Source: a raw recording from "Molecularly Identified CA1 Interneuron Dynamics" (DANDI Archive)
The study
The authors use 3D two-photon calcium imaging of inhibitory interneurons in hippocampal area CA1 of head-fixed mice running voluntarily on a treadmill for water, and identify subtypes by molecular markers where possible. The collection was made to examine the dynamics of the different subtypes in relation to behaviour; it holds 231 cell regions over 3 imaging sessions.

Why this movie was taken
It is one recording of many, not chosen for what it shows. Awake male mouse tg19, 60 days old, experiment group imvgat. A single panel shows a 46 x 33 pixel patch, enlarged 10-fold, around the cell body of one interneuron of unknown subtype. Grey level is GCaMP6f fluorescence, brighter when calcium rises; fine flickering speckle is photon noise. The clip has 175 frames over 118.8 s, about 0.68 s apart, each the average of 3 raw frames (rate taken as 4.39 Hz), lightly smoothed, at one fixed contrast. Fast events are blurred; motion and bleaching are not corrected. No scale is recorded; orientation may be rotated or mirrored. The mouse runs from 15 to 43 s and otherwise rests; water comes at 16, 22, 24, 29, 41 and 42 s.

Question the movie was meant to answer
Does this interneuron's calcium signal vary over time, and does any variation relate to running, rest or water delivery?

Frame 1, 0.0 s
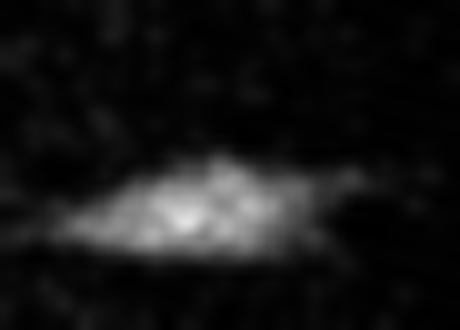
A single CA1 interneuron, one of the inhibitory cells that release GABA onto pyramidal cells and other interneurons, is being watched in an awake mouse at rest, 15 s before it runs. The cell has a spindle-shaped body that narrows into a probable dendrite at one end, and at the other gives off what look like two thinner processes. This bipolar outline occurs in several CA1 interneuron classes, so it does not identify the subtype.

When such a cell fires, calcium enters through voltage-gated channels, binds GCaMP6f and raises its fluorescence; pumps and buffers then clear it over hundreds of milliseconds or more. Interneurons often fire continuously, so the signal tends to follow firing rate rather than single spikes. In other work, many CA1 interneurons become more active during running, driven by local pyramidal cells and by septal and other long-range inputs, while some subtypes are suppressed. The recording tests whether this cell follows running, rest or water.

The soma is already clearly fluorescent against dark surroundings. That could reflect ongoing resting activity, a decaying earlier transient, or simply strong indicator expression; one frame cannot separate these. The brighter patches within the soma are probably uneven indicator and photon noise rather than local calcium events.

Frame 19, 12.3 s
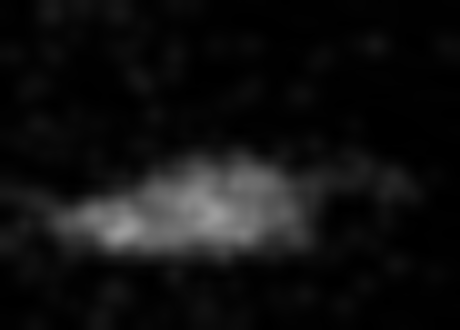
The resting interneuron's somatic calcium signal drifts downward over these 12 s, losing nearly a third of its brightness without a clear burst-like rise. The whole soma dims gradually, while its bright patches keep changing place, which supports reading them as noise rather than local calcium events.

The decline is too slow for one brief transient, since GCaMP6f usually falls within a second or two. A gradual drop in firing rate, probably as excitatory drive weakens during immobility, would fit: calcium entry would decrease and extrusion would settle the cell at a lower level. The soma keeps its size and place, so a large loss of focus is unlikely. Bleaching could still give the same fading, so reduced firing is not established. Brightening during running would not settle this, because a partly bleached cell can still respond; a fade whose rate differs between rest periods would be better evidence.

The upper of the two thin processes reappears and can be followed farther from the soma, whereas the lower one is not consistently visible and should be considered doubtful.

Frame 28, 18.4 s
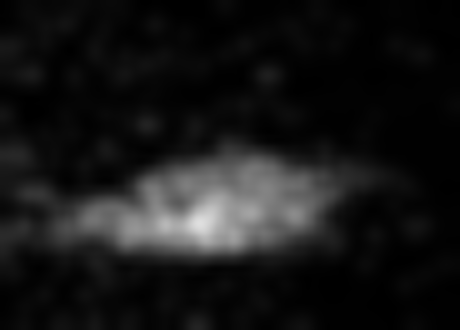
The interneuron's somatic calcium begins to climb as the mouse starts running. The soma is at its dimmest in the last second of rest, is already slightly brighter at run onset (15 s), and then gains in most frames to 18.4 s, ending about a third above its late-rest level. The gain is larger in the half of the soma away from the tapering process, where a small sideways shift of the cell at run onset may contribute; the brightest patch, at its lower edge at 18.4 s, appears in a single frame and is probably noise.

A gradual build-up over about three seconds fits a rising firing rate, with calcium entry outpacing extrusion, better than one sharp burst. Septal and local pyramidal drive during locomotion are plausible sources, but neither is visible here. The rise appears to begin just before the water at 16 s, so reward is unlikely to have started it, though licking could add to it and event times are known only to about a second.

The recovery shows that the indicator still responds, but it does not exclude bleaching as a contributor to the earlier fade.

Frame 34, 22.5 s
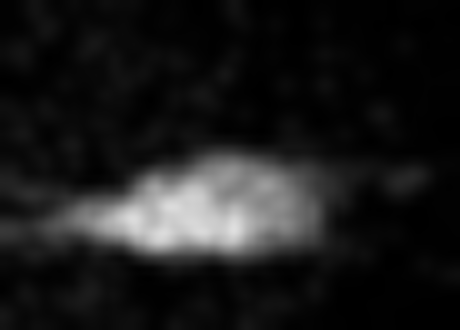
The running interneuron's somatic calcium climbs again, in two phases: it holds roughly level, perhaps dipping slightly, from 18.4 to about 20.5 s, then rises from 21.2 s to its highest level since running began at 22.5 s. Calcium entry probably roughly balanced extrusion during the plateau, and firing then increased enough to tip the balance upward. Such a staged rise suggests that excitatory drive varies within the run rather than simply switching on at its start.

The latest gain is strongest in the half of the soma leading into the tapering process, and persists over the last two frames, so it is less likely to be noise alone. The dimmer half may contain more nucleus, which usually holds little GCaMP6f, or lie slightly out of focus.

Water arrives at about 22 s, but the climb appears to start just before it, so reward alone is unlikely to have triggered it. Running speed, anticipation or movement in depth remain possible.

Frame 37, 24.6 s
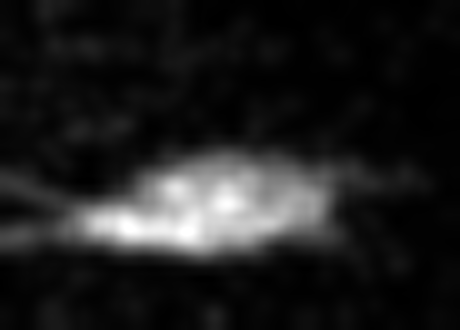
The running interneuron keeps building calcium, reaching its highest level of the run by about 23.9 s and holding it at 24.6 s, about twice its late-rest level. The continued rise over several frames suggests that firing is sustained or still increasing, with entry outpacing extrusion until the two come closer to balance. The half of the soma leading into the tapering dendrite remains brightest, but the other half has at least doubled too. The brightness difference therefore mostly reflects lasting structure or focus, not a local calcium rise confined to the dendritic side.

The tapering dendrite brightens along with the soma and shows a fork into two thin branches, each two to four times brighter than before the run while the dark tissue beside them stays dark. Calcium is probably rising in the dendrite with the soma. In other CA1 interneurons, dendritic and somatic calcium rise together during locomotion, probably through back-propagating spikes (PMC6428725). A small shift in focus could still exaggerate the branches. A faint lower process at the opposite end appears in the last two frames, so it is less doubtful than I suggested.

Water at 22 s could have added to the rise, but the delivery near 24 s brings no clear further step yet.

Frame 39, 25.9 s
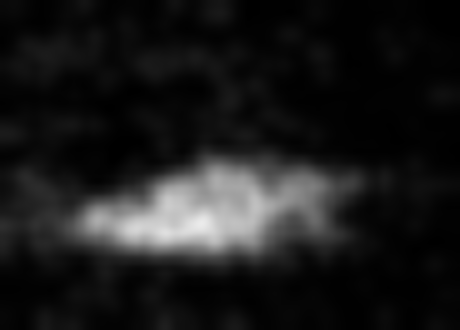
The running interneuron holds its high calcium level to 25.3 s, then loses about a sixth of its brightness by 25.9 s while the mouse is still running. The soma dims along most of its length, including the half leading into the dendrite, but stays well above its resting level. A drop within about 0.7 s is compatible with GCaMP6f decay if firing slowed and extrusion overtook entry, possibly through weaker excitation or inhibition from other interneurons.

Movement is an alternative: the far end of the soma changes outline and shows a dark notch at 25.9 s, which a calcium fall alone would not readily produce. The forked dendrite dims by about a third already at 25.3 s, while the soma is still bright, so a small focus shift probably affected it. Both branches nevertheless remain brighter than before the run, so their brightening was not only a focus effect.

No further rise follows the water near 24 s, and this single lower frame does not establish a lasting decline.

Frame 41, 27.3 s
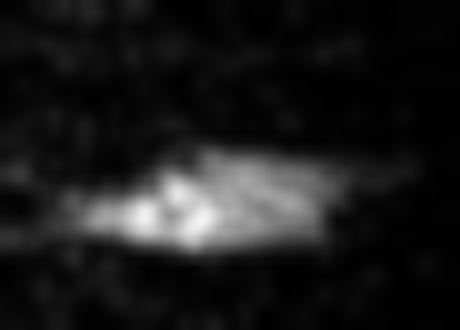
The interneuron's somatic calcium is now lower than at 24.6 s, though still well above rest, as the mouse runs on. The soma partly recovers at 26.6 s, then falls again at 27.3 s to nearly a fifth below its 24.6 s level. These swings are close to the frame-to-frame scatter, but all three frames since 25.3 s lie below the earlier plateau, so the drop at 25.9 s was not just one noisy frame. Calcium entry has probably weakened somewhat, letting extrusion lower the signal. The treadmill record shows the mouse running more slowly since about 24 s (near 11 cm/s, against 18 to 20 cm/s earlier), so weaker locomotor drive is possible.

The dark notch at the far end has filled in by 26.6 s, which supports a passing movement or noise there rather than local calcium loss. The three bright patches at 27.3 s appear in one frame only and do not establish local calcium events. The forked dendrite and the upper thin process flicker faintly but remain brighter than before the run.

No water arrives in this interval, so the raised level does not need a fresh reward to persist.

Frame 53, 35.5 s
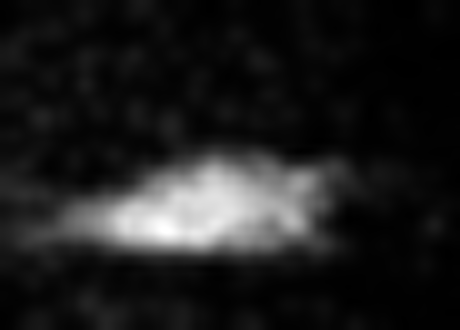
The running interneuron's somatic calcium falls to a trough at 28.0 s and then climbs back gradually, nearly to its earlier peak by 35.5 s. At 28.0 s the soma is more than a quarter dimmer than at 24 to 25 s, having lost over half of its running gain in less than three seconds, along its whole length. It stays low to about 30 s, is brighter from 31.4 s and rises steadily after 33.5 s.

The fall fits reduced firing with extrusion overtaking calcium entry, though movement during running may add to it. The climb over several seconds implies firing that increases progressively, since GCaMP6f would mostly decay within a second or two without fresh entry. Average treadmill speed stays near 10 to 11 cm/s through this recovery, so speed alone does not explain it; arousal, accumulated network drive or less inhibition are better guesses.

Water at 29 s brings no immediate step, but the slow climb begins soon after, so a delayed contribution cannot be excluded. The intense spot at 31.4 s lasts one sampled frame and is probably noise. The far end keeps changing outline, so movement could contribute to the smaller changes.

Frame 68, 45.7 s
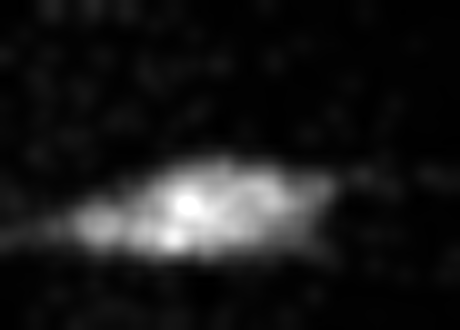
The interneuron keeps its calcium high to the end of the run, and begins to lose it about when the mouse stops at 43 s. The soma edges up from 36 s and is on average near its brightest from 40 to 43 s, about twice its pre-run level, so firing probably remains high with calcium entry and extrusion near balance. Treadmill speed is only moderate here, about half that of the early run, so calcium is not simply following speed. The first lower frames come at 43.7 and 44.4 s; by 45.7 s, after a partial rebound, the soma is about an eighth dimmer, including the half leading into the dendrite.

Only about a quarter of the running gain is lost in the nearly three seconds since stopping, less than in the dip at 28 s over a similar time. Firing therefore probably tapers off rather than ending with the run, perhaps while the animal licks or stays aroused; neither is shown. Brightness that outlasts running also makes running-related movement a weaker explanation for the whole elevation.

The strong patch near the dendrite at 41.0 s coincides with water, but is gone by 42.3 s despite the second delivery, and the whole soma shows no step, so a reward response is not established.

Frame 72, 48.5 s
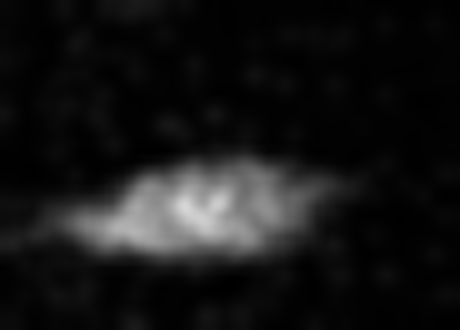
The interneuron is losing the calcium it built up during the run, and the fall is now faster. The soma holds at 46.4 s near its 45.7 s level, dims outside its centre by 47.1 s, and is clearly lower along its length at 47.8 and 48.5 s. By 48.5 s, five to six seconds after the mouse stopped, a little over half of the running gain has gone.

Firing has probably slowed further, letting extrusion overtake calcium entry. The dip during running showed that this cell can lose a similar share of its signal in under three seconds, if movement did not cause it. The slower loss after stopping therefore suggests that excitatory drive tapered off over several seconds instead of ending with locomotion. Lingering arousal or licking after the 41 and 42 s water could have sustained it; neither is shown.

The soma keeps its overall outline, and both the tapering dendrite and the base of the upper process remain visible, so a large focus shift is less likely, though a small one is possible. The soma is still brighter than just before the run, so it has not yet returned to its earlier resting level.

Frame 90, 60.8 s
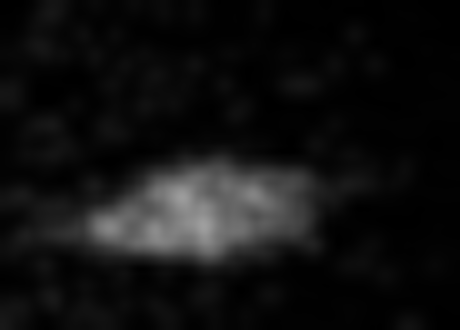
The resting interneuron continues to lose somatic calcium, mostly early, and then settles into a much slower decline. The soma is clearly dimmer by 50.5 s, changes little at 52.6 s, is slightly lower from 54.6 to 58.7 s, and is lowest at 60.8 s. Single late steps are close to the flicker, but together they amount to nearly a fifth of the signal over ten seconds. By 60.8 s the soma is back to about its level just before the run, some 18 s after the mouse stopped.

The early fall fits extrusion overtaking calcium entry as firing slowed. The later tail is too slow for GCaMP6f clearance alone, so firing has probably dropped to a lower rate and is easing down as excitatory drive wanes in immobility. Slow calcium extrusion, bleaching or a small focus shift could add to it. The downward drift resembles that of the first 12 s, which may also have been a slow return toward rest after activity before the recording.

No burst-like rise appears here. The dark spot within the soma at 52.6 s does not persist, so it is probably noise rather than a clear view of the nucleus.

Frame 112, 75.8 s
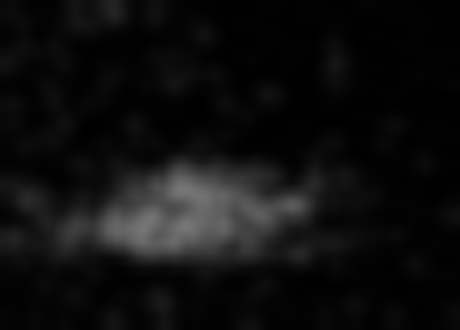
The resting interneuron keeps losing somatic calcium slowly, more than 30 s after the run ended, so the level at 60.8 s was not its floor. The soma holds roughly steady to 65.5 s, is dimmer by 68.3 s, changes little through 73.1 s and is faintest at 75.8 s. The fall runs along the whole cell, without a burst-like rise in the sampled frames.

Calcium left over from the run should have been cleared long before this, so the fade probably follows a gradual decline in ongoing firing as excitatory drive or arousal wanes during immobility. No water arrives here to renew the drive. Bleaching or slow focus drift could give a similar fade; the uneven far end of the soma makes some movement plausible. Renewed brightening without running would suggest that locomotion is not the only drive.

The bright streak across the soma at 71.0 s is gone by 73.1 s, so it is probably noise or brief motion.

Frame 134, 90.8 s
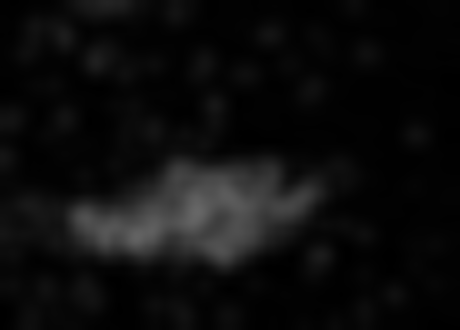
The resting interneuron loses a little more somatic calcium, nearly 50 s after the run, and then levels off for several seconds. The soma holds about level from 75.8 to 80.6 s, dims by roughly a sixth by about 84 s, and stays there to 90.8 s apart from flicker, with no burst-like rise. It is now well below its level before the run.

Firing has probably eased further as excitatory drive wanes during immobility, though so slow a fade also fits bleaching or focus drift. The whole soma has dimmed in about the same proportion and kept its size, and the base of the upper process and the start of the tapering dendrite stay distinct at 90.8 s. This argues against a large loss of focus but not against bleaching.

The dark centre in the soma at 90.8 s could be a nucleus low in GCaMP6f, but it is not consistent across frames and may be noise.

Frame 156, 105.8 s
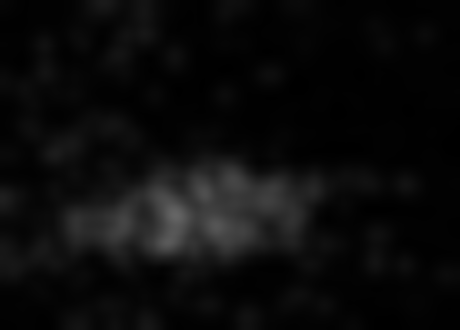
The resting interneuron is close to its lowest calcium level so far, more than a minute after the run. After a small step down at 91 s the soma stays about level to 95.6 s and is about a tenth dimmer on average from 98.3 to 105.8 s, a slow residual fade that shows across many frames though not in any single one. Most of the post-run decline is over, and no burst-like rise appears.

The likely state is low, fairly steady firing, with weak calcium entry matched by extrusion while excitatory drive stays low in immobility. A silent cell with residual baseline GCaMP6f would look much the same, and bleaching could explain the residual fade.

At the end opposite the tapering dendrite, the two thin processes come and go in single frames, but averaged over several seconds neither gains nor loses clearly. The lower one is barely above the background, so it remains faint evidence only, and their flicker is better read as noise than as alternating focus or calcium events. The changing patches within the soma also remain best read as noise.

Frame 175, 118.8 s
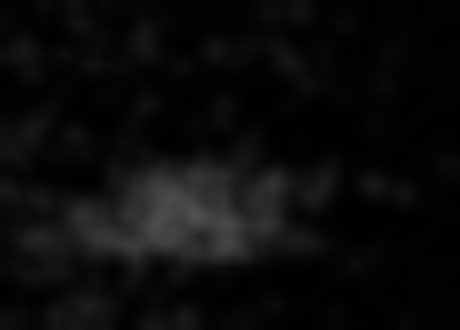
The resting interneuron ends the recording at a low calcium level that is now flat within the noise. The soma holds about level from 105.8 to 112.0 s, dips to its faintest frame at 114.7 s, partly recovers at 116.8 s and is nearly as faint again at 118.8 s. These steps barely exceed the flicker, so low, fairly steady firing or near-silence with residual indicator fluorescence remains the likely state. No burst-like rise appears.

Across the recording, this cell's calcium rose from run onset in stages, dipped midway through the run, climbed again, and began to fall about when the mouse stopped, taking five to six seconds to lose half its gain. It then fell slowly for about a minute to roughly half its pre-run level. That fits an interneuron probably driven by locomotion or the associated arousal, with no consistent step after water and no simple match to running speed. Bleaching at a steady rate would not give a fade that slows nearly to zero, so it can explain only part of the decline. There is only one run, water came only within it, and movement is uncorrected, so the link to running is suggestive rather than proven.

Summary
A CA1 interneuron's GCaMP6f signal reflects the balance between calcium entry during firing and calcium extrusion, so in a steadily firing cell it roughly follows rate. This cell began at rest with a moderately bright soma (0.0 s) and faded by nearly a third until about 14 s. Calcium rose from run onset at 15 s, roughly held level to 20.5 s, then climbed to about twice its pre-run level by 24 s (24.6 s). It fell by more than a quarter to a trough at 28 s, then climbed again to a similar peak by 38 to 43 s. It began to fall about when the run ended at 43 s, lost half its gain by 48.5 s, and returned to its pre-run level near 61 s. It kept drifting down through rest (75.8 s) and was nearly flat, at about half the pre-run level, from 106 s.

Firing was probably raised by excitatory drive linked to locomotion or arousal, then waned with immobility. Inputs and spikes were not recorded, and bleaching or focus drift may add to the slow fade.

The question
The movie answers partly. The somatic signal clearly varies: it is much brighter during running (24.6, 35.5 s) than in late rest (75.8, 118.8 s), and the rise after 15 s cannot be bleaching. The relation to running is positive but loose. The signal builds in stages, dips mid-run, falls slowly after stopping, and differs between rest periods. It does not track speed within the run: averaged treadmill speed was highest at 16 to 24 s, before calcium peaked, and about 11 cm/s through the second climb. In another session from the same mouse, a cell so alike in shape that it is probably the same one also brightened at the onset of both runs and dimmed slowly after both, which supports the link. Water brings no consistent step: the climb near 22 s appears to start before delivery, the signal falls after the water at 24 s, and the climb after 29 s is gradual. A reward contribution is not excluded, because all water came within one run. Uncorrected movement also limits the conclusion.

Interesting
1. Calcium does not mirror speed. It halves its gain between 25 and 28 s as the mouse slows, then recovers fully at an unchanged speed, and after the stop it needs five to six seconds to lose half its gain. Most CA1 parvalbumin and somatostatin interneurons correlate positively with speed in other work (PMC10808551), so this cell may follow arousal or a slowly building network drive instead. The time course is fairly certain, though movement may deepen the dip; the cause is not. Pupil and lick recordings across many runs would test this.

2. The signal declines for over a minute at rest, and the first 14 s also fade. Drive may wane slowly during immobility, perhaps through neuromodulators. The fade slows from about 2% per second to nearly zero, and the soma keeps its size, so steady bleaching or defocus is unlikely to explain all of it. A neural cause is still unproven. A calcium-insensitive red marker in the same cell and longer rest periods would separate these; blocking cholinergic or noradrenergic receptors would test modulation.

3. The forked dendrite brightens with the soma during running, while dark tissue beside it does not, and it dims again at rest. This could mean dendritic calcium entry carried by back-propagating spikes, as reported in CA1 interneurons during locomotion (PMC6428725). Confidence is moderate, since small focus shifts also change the fork, as at 25.3 s. Fast volumetric imaging with motion correction would test it.

